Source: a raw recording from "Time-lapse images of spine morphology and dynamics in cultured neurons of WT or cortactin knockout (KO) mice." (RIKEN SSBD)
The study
Two confocal experiments compare cultured neurons from wild-type mice and mice lacking cortactin, an F-actin- and Arp2/3-binding protein concentrated in dendritic spines. One follows spine shape over 80 min; the other follows GFP-actin turnover in single spines after photobleaching.

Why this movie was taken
It is one knockout recording from the spine-shape experiment, collected for comparison with wild type. It shows dendrites and spines of living hippocampal CA1 pyramidal neurons (slice culture is inferred; culture age unknown). Grey is green fluorescence, inferred to be a cell fill showing shape; the construct is not recorded. There is one panel, with 5 frames at 0, 21, 40, 61 and 80 min and no recorded stimulus or drug. The field is about 51 by 50 µm, 0.0515 µm per pixel after 2x enlargement. Each frame is a maximum projection of a separate z-stack (17 to 20 planes, 0.5 µm apart). Depth covered differs, so processes near the top or bottom of the stack can fade or appear for that reason alone. Laser power was slightly lower in the third frame. Frames were lightly smoothed and aligned by x-y translation; contrast is fixed, with brightest pixels clipped and no bleaching correction.

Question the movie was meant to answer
Do the number, shape or size of spines on cortactin-knockout dendrites change over 80 min, and if so, how?

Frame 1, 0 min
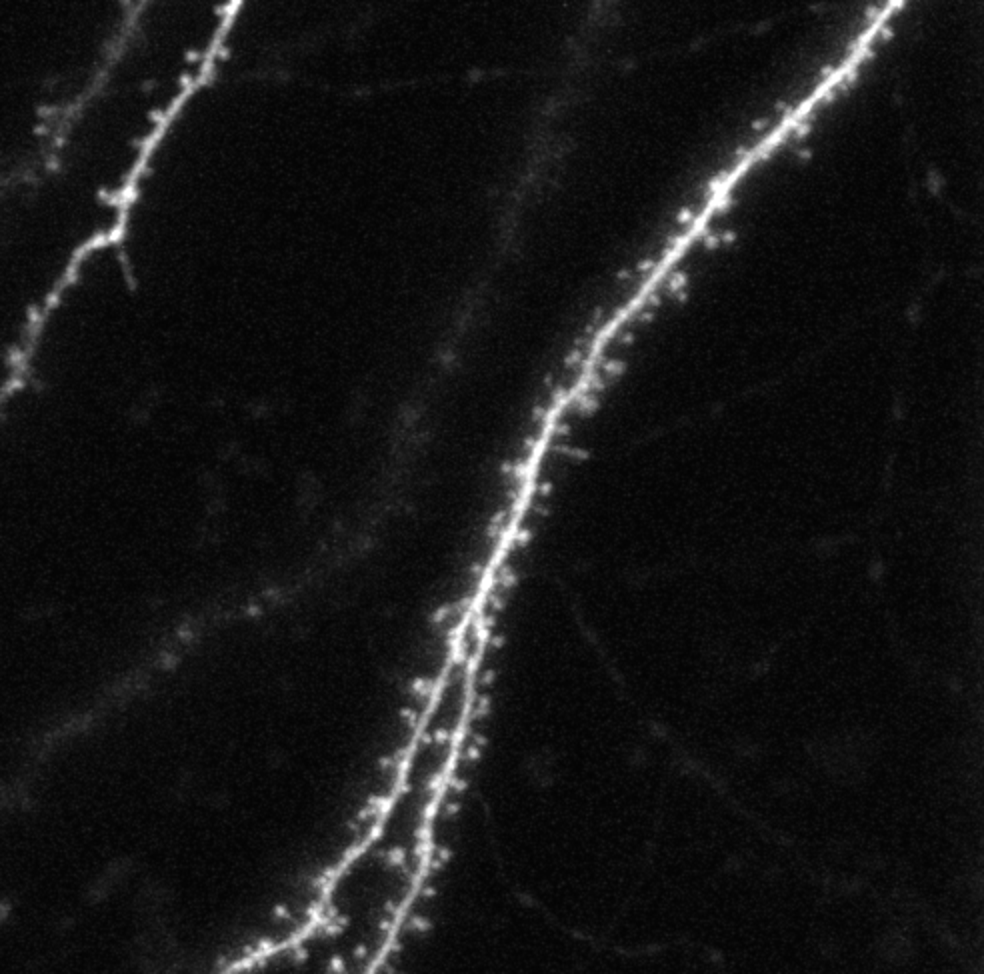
These are dendrites of living CA1 pyramidal neurons without cortactin, and they still carry many spines, the small protrusions that receive most excitatory synapses. In each spine, branched actin nucleated by Arp2/3 supports the head, while filament turnover lets it swell, shrink, extend or retract over minutes. Cortactin normally binds Arp2/3 and stabilises the branches, so its loss could leave heads smaller or less stable, unless related proteins compensate. The experiment follows individual spines for 80 min without a recorded stimulus, so it probes spontaneous remodelling.

At the start, the long dendrite is densely lined with spines, many with a rounded head on a short neck and others stubby, and it appears to split into two spiny daughter branches, though a projection cannot exclude crossing. Cortactin is therefore not strictly required to have heads; whether density or size is abnormal needs the wild type. The shafts are smooth and continuous, without the beading of injured dendrites. At its bend, the neighbouring dendrite bears a thin, headless protrusion about 2.5 µm long, filopodium-like and probably among the more motile structures; another slender one projects from the main dendrite. The faint beaded threads are probably axons. One frame cannot show which protrusions are stable.

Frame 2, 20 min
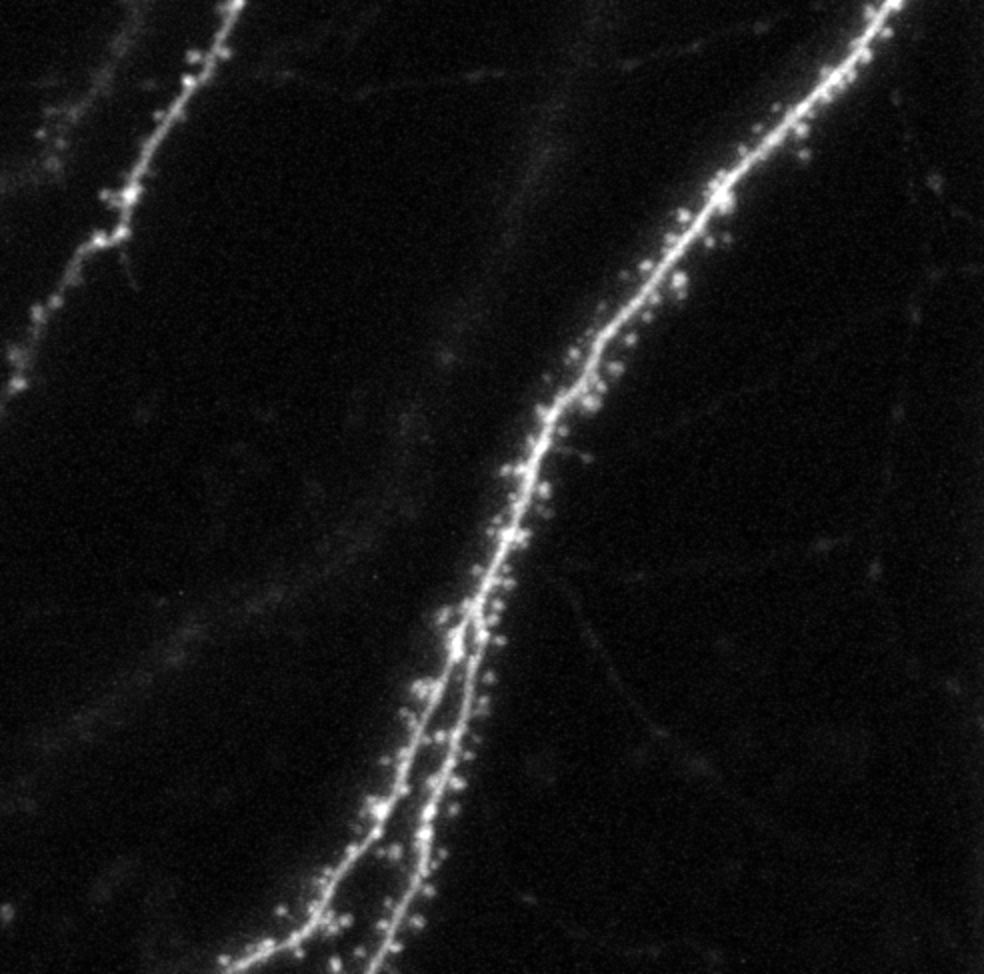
Without cortactin, most spines hold their place and general shape over these first 20 minutes. Along the main dendrite and both daughter branches, nearly all the heads can be matched one to one, with no clear gain or loss. In other neurons most spine actin turns over within a minute, with a slower pool lasting about 17 min [PMC4122166], so these heads are probably being rebuilt while keeping their form. Cortactin is evidently not needed for that persistence on this timescale.

Smaller changes are superimposed. The slender protrusion on the main dendrite now has a thinner, fainter stalk ending in a small knob. It holds only about half its earlier fill signal, so it has probably given cytoplasm back to the dendrite rather than only redistributed it, unless it tilted out of the sampled depth. A few neighbouring heads look smaller or dimmer, others fuller, as expected of spontaneous fluctuation. The filopodium-like protrusion at the bend is about as long but has lost more than half its signal. Its parent shaft and the blurred dendrites dimmed too, though less, so sampled depth probably contributes, while thinning cannot be excluded; retraction is not seen.

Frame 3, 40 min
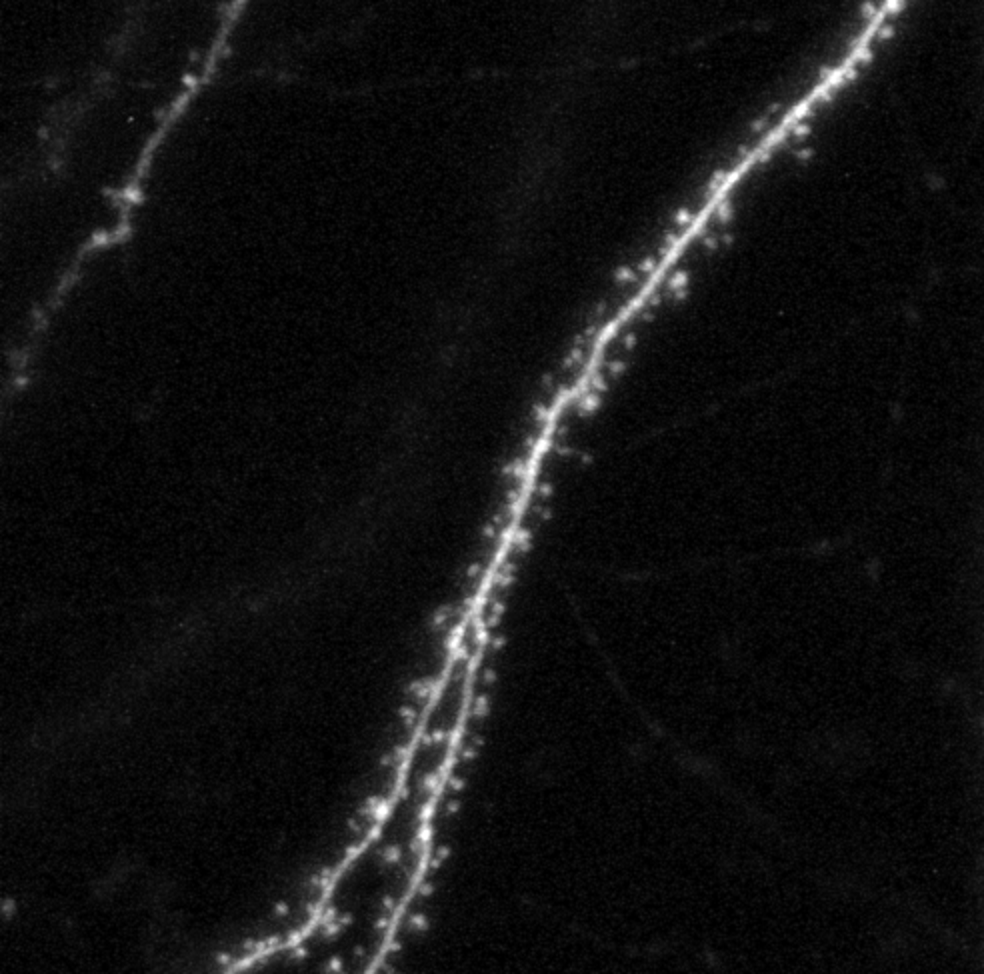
Without cortactin, one spine has probably enlarged its head while most of its neighbours kept theirs. On the upper main dendrite, a protrusion that was a small, dim dot at 20 min now has a broad, bright head with nearly four times the fill signal. Lower laser power cannot explain that, and nearby spines did not brighten with it, though a head swinging out from a deeper plane could contribute. If it is growth, actin assembly probably outpaced disassembly in that one head, so Arp2/3 may still be activated there by other promoters such as WAVE or N-WASP. The cause is unknown, and one 20-minute gap cannot show how fast it grew.

Elsewhere most spines can still be matched. The slender protrusion keeps its tip knob, and its stalk has begun to thicken near the shaft despite the weaker laser, so cytoplasm is probably re-entering its base. The filopodium-like protrusion at the bend has faded to a bare trace next to the shaft, its outer half lost in the noise. Its parent dendrite faded strongly too, probably through depth and laser power, so retraction cannot be claimed.

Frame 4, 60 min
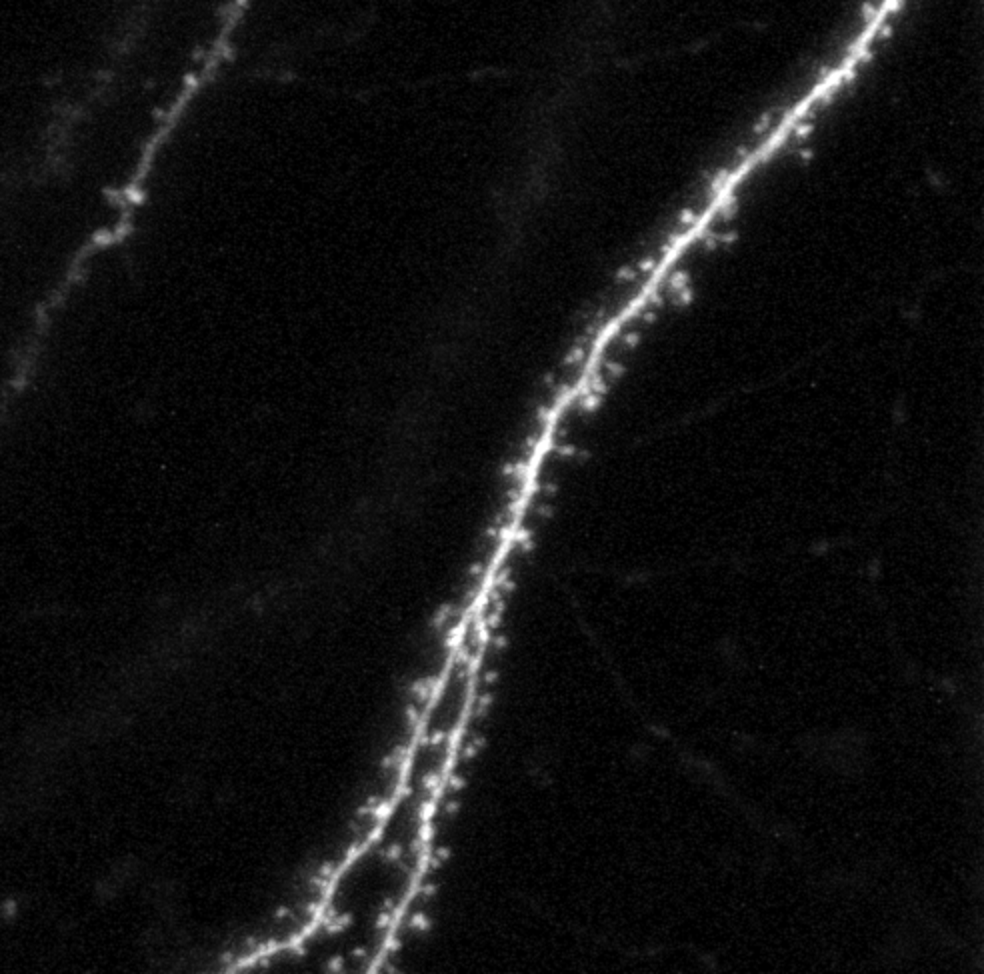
Without cortactin, several spines reshape over these 20 minutes while most stay in place, so the remodelling happens within existing protrusions more than by gain or loss of spines. The slender protrusion shows this best: the swelling near the shaft has more than doubled its fill signal while the tip knob has faded slightly, with little change in overall length. The base gained far more than the tip lost, so most of the added cytoplasm probably entered from the dendrite, with local actin assembly a possible driver, although a tilt in depth could contribute.

On the upper dendrite, the smaller of two adjoining heads is now fuller and extends farther out, becoming comparable to its neighbour, which has not grown. Just above it, a spine now shows a clear neck running to its outer head, which has broadened and looks slightly forked, while the head beside it stays separate. Across the shaft, the head that was enlarged at 40 min has already lost about a third of its signal despite the restored laser power, though it is still broad. Changes therefore run in opposite directions, which fits local control of actin assembly, with depth contributing.

At the bend of the neighbouring dendrite, a faint trace follows the line of the filopodium-like protrusion over most of its length, so it is probably still there.

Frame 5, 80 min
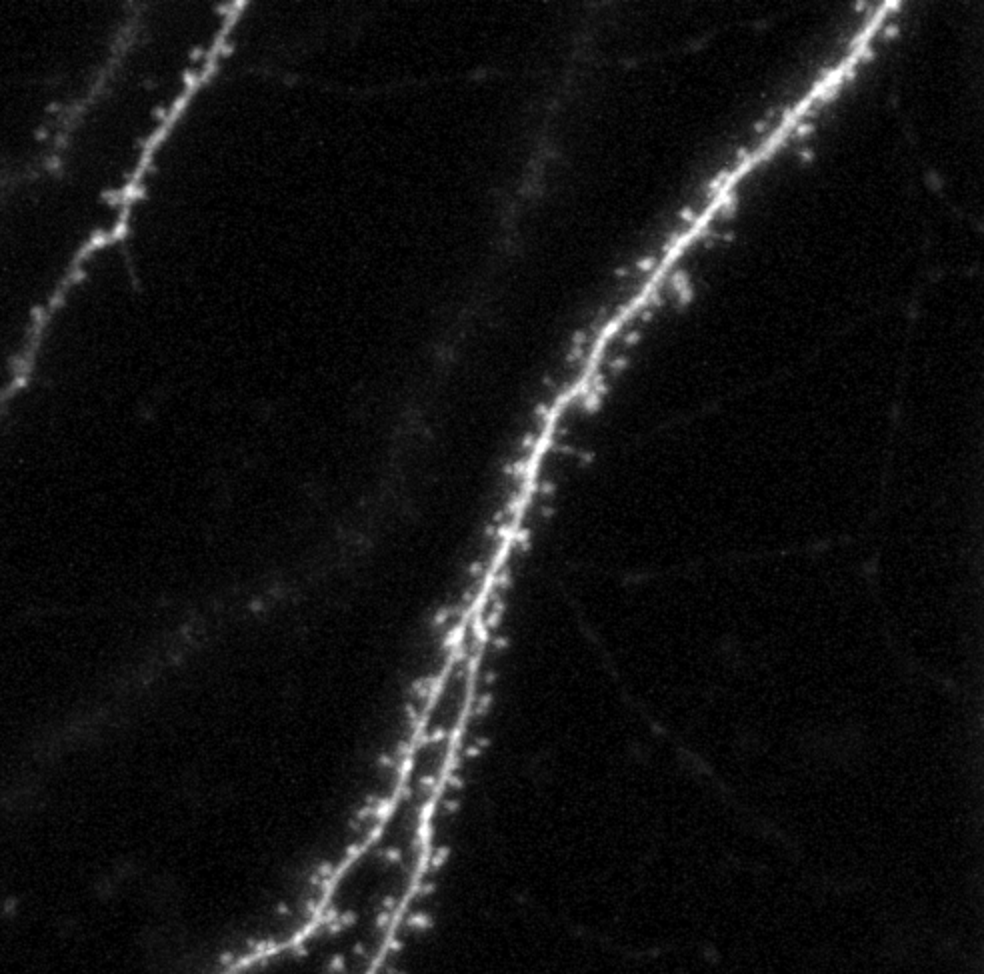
Without cortactin, the enlarged head on the upper main dendrite has shrunk back to about the size it had at the start, so its growth was not kept. The slender protrusion has also reversed its last change: the swelling near its base has lost more than half its fill signal and the tip knob, about twice as bright, is distinct again, at nearly the same length. The base lost more than the tip gained, so some cytoplasm and actin probably moved outward while the rest returned to the dendrite, though tilt in depth could contribute.

The forked spine higher up has become smaller and fainter, and the two adjoining heads now look like one elongated mass, perhaps because they moved closer. Farther down, on the other side of the shaft, a rounded head stands where there was only a faint smudge, with more than twice its signal, while a nearby spot close to the shaft is no longer distinct. This could be growth, a new head or one spine shifting position. Most other spines can still be matched.

The filopodium-like protrusion at the bend is plainly visible again at its original site and about its original length, though fainter than at the start. Its parent dendrite and a neighbouring spiny dendrite also became clearer, so sampled depth best explains the deep fading, and it probably persisted.

Over 80 min, these dendrites largely keep their spine number while individual shapes fluctuate.

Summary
In these CA1 dendrites without cortactin, most spines persist for 80 min while a minority change shape. In other work, most spine actin turns over within a minute and a slower pool in about 17 min [PMC4122166], so a stable head is probably one whose filaments are replaced as fast as they are lost. From 0 to 20 min nearly all heads on the main dendrite and its two apparent daughter branches can be matched. By 40 min one small upper spine has a much broader head with nearly four times the fill signal; it is dimmer but still broad at 60 min and small again at 80 min. A slender protrusion goes from rod-like (0 min) to a thin stalk with a tip knob (20 min), thickens near its base while keeping the knob (40 min), swells strongly there (60 min) and regains a clear knob as the base thins (80 min), at nearly constant length. At 80 min a rounded head stands where only a faint smudge was seen before. The headless protrusion at the neighbouring dendrite's bend fades and reappears with its parent shaft, so it probably persisted. Other Arp2/3 activators may support this remodelling.

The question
The movie answers it partly. Spine number shows no clear change: most heads match between 0 and 80 min, and no gain or loss is certain, the head that appears at 80 min being the best candidate for a gain. Shape and apparent size do change in individual spines, in both directions and often reversibly. The best evidence is the upper spine that enlarges between 20 and 40 min and is small again by 80 min, and the slender protrusion at 20, 60 and 80 min. Matched heads show no net brightening or dimming from start to end. Varying depth makes small brightness changes unreliable, and 20-minute gaps hide fast events. In two wild-type recordings, heads persist at least as well and individual heads fluctuate over a similar range, so this remodelling is not obviously abnormal; one knockout and two wild-type fields cannot exclude a modest effect. In cultured hippocampal neurons, cortactin loss left resting spine density, spine motility and actin turnover unchanged but abolished head growth after chemical LTP [PMC8303107], which fits the persistence seen here without a stimulus.

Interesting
1. One upper spine enlarges by 40 min and is small again by 80 min, while its close neighbours do not follow. This could be a local burst of actin assembly that was not stabilised. Wild-type heads also change more than twofold in 20 min, so nothing here ties the reversal to the missing cortactin. Confidence is moderate for the change, low for the cause. Imaging every minute with a cell fill and labelled actin, in wild type, knockout and cortactin-rescued neurons, would test it.

2. The slender protrusion changes its fill while keeping its length. Its total signal halves by 20 min, and the base swelling at 60 min gains far more than the tip loses, so cytoplasm is probably exchanged with the dendrite as well as shifted along a core that holds length. Confidence is moderate, because tilt could mimic this. Finer z-sampling with labelled actin, with and without Arp2/3 inhibition, would test it.

3. The headless protrusion at the bend occupies the same site at 0 and 80 min, with faint traces at 40 and 60 min. An axonal contact may anchor it; some filopodium-axon contacts last at least an hour in culture [PMC3049770]. It faded more than its parent shaft by 20 min, so it may also have thinned. Confidence is moderate for persistence, low for the anchor. Full-depth imaging followed by electron microscopy or synaptic markers would test it.

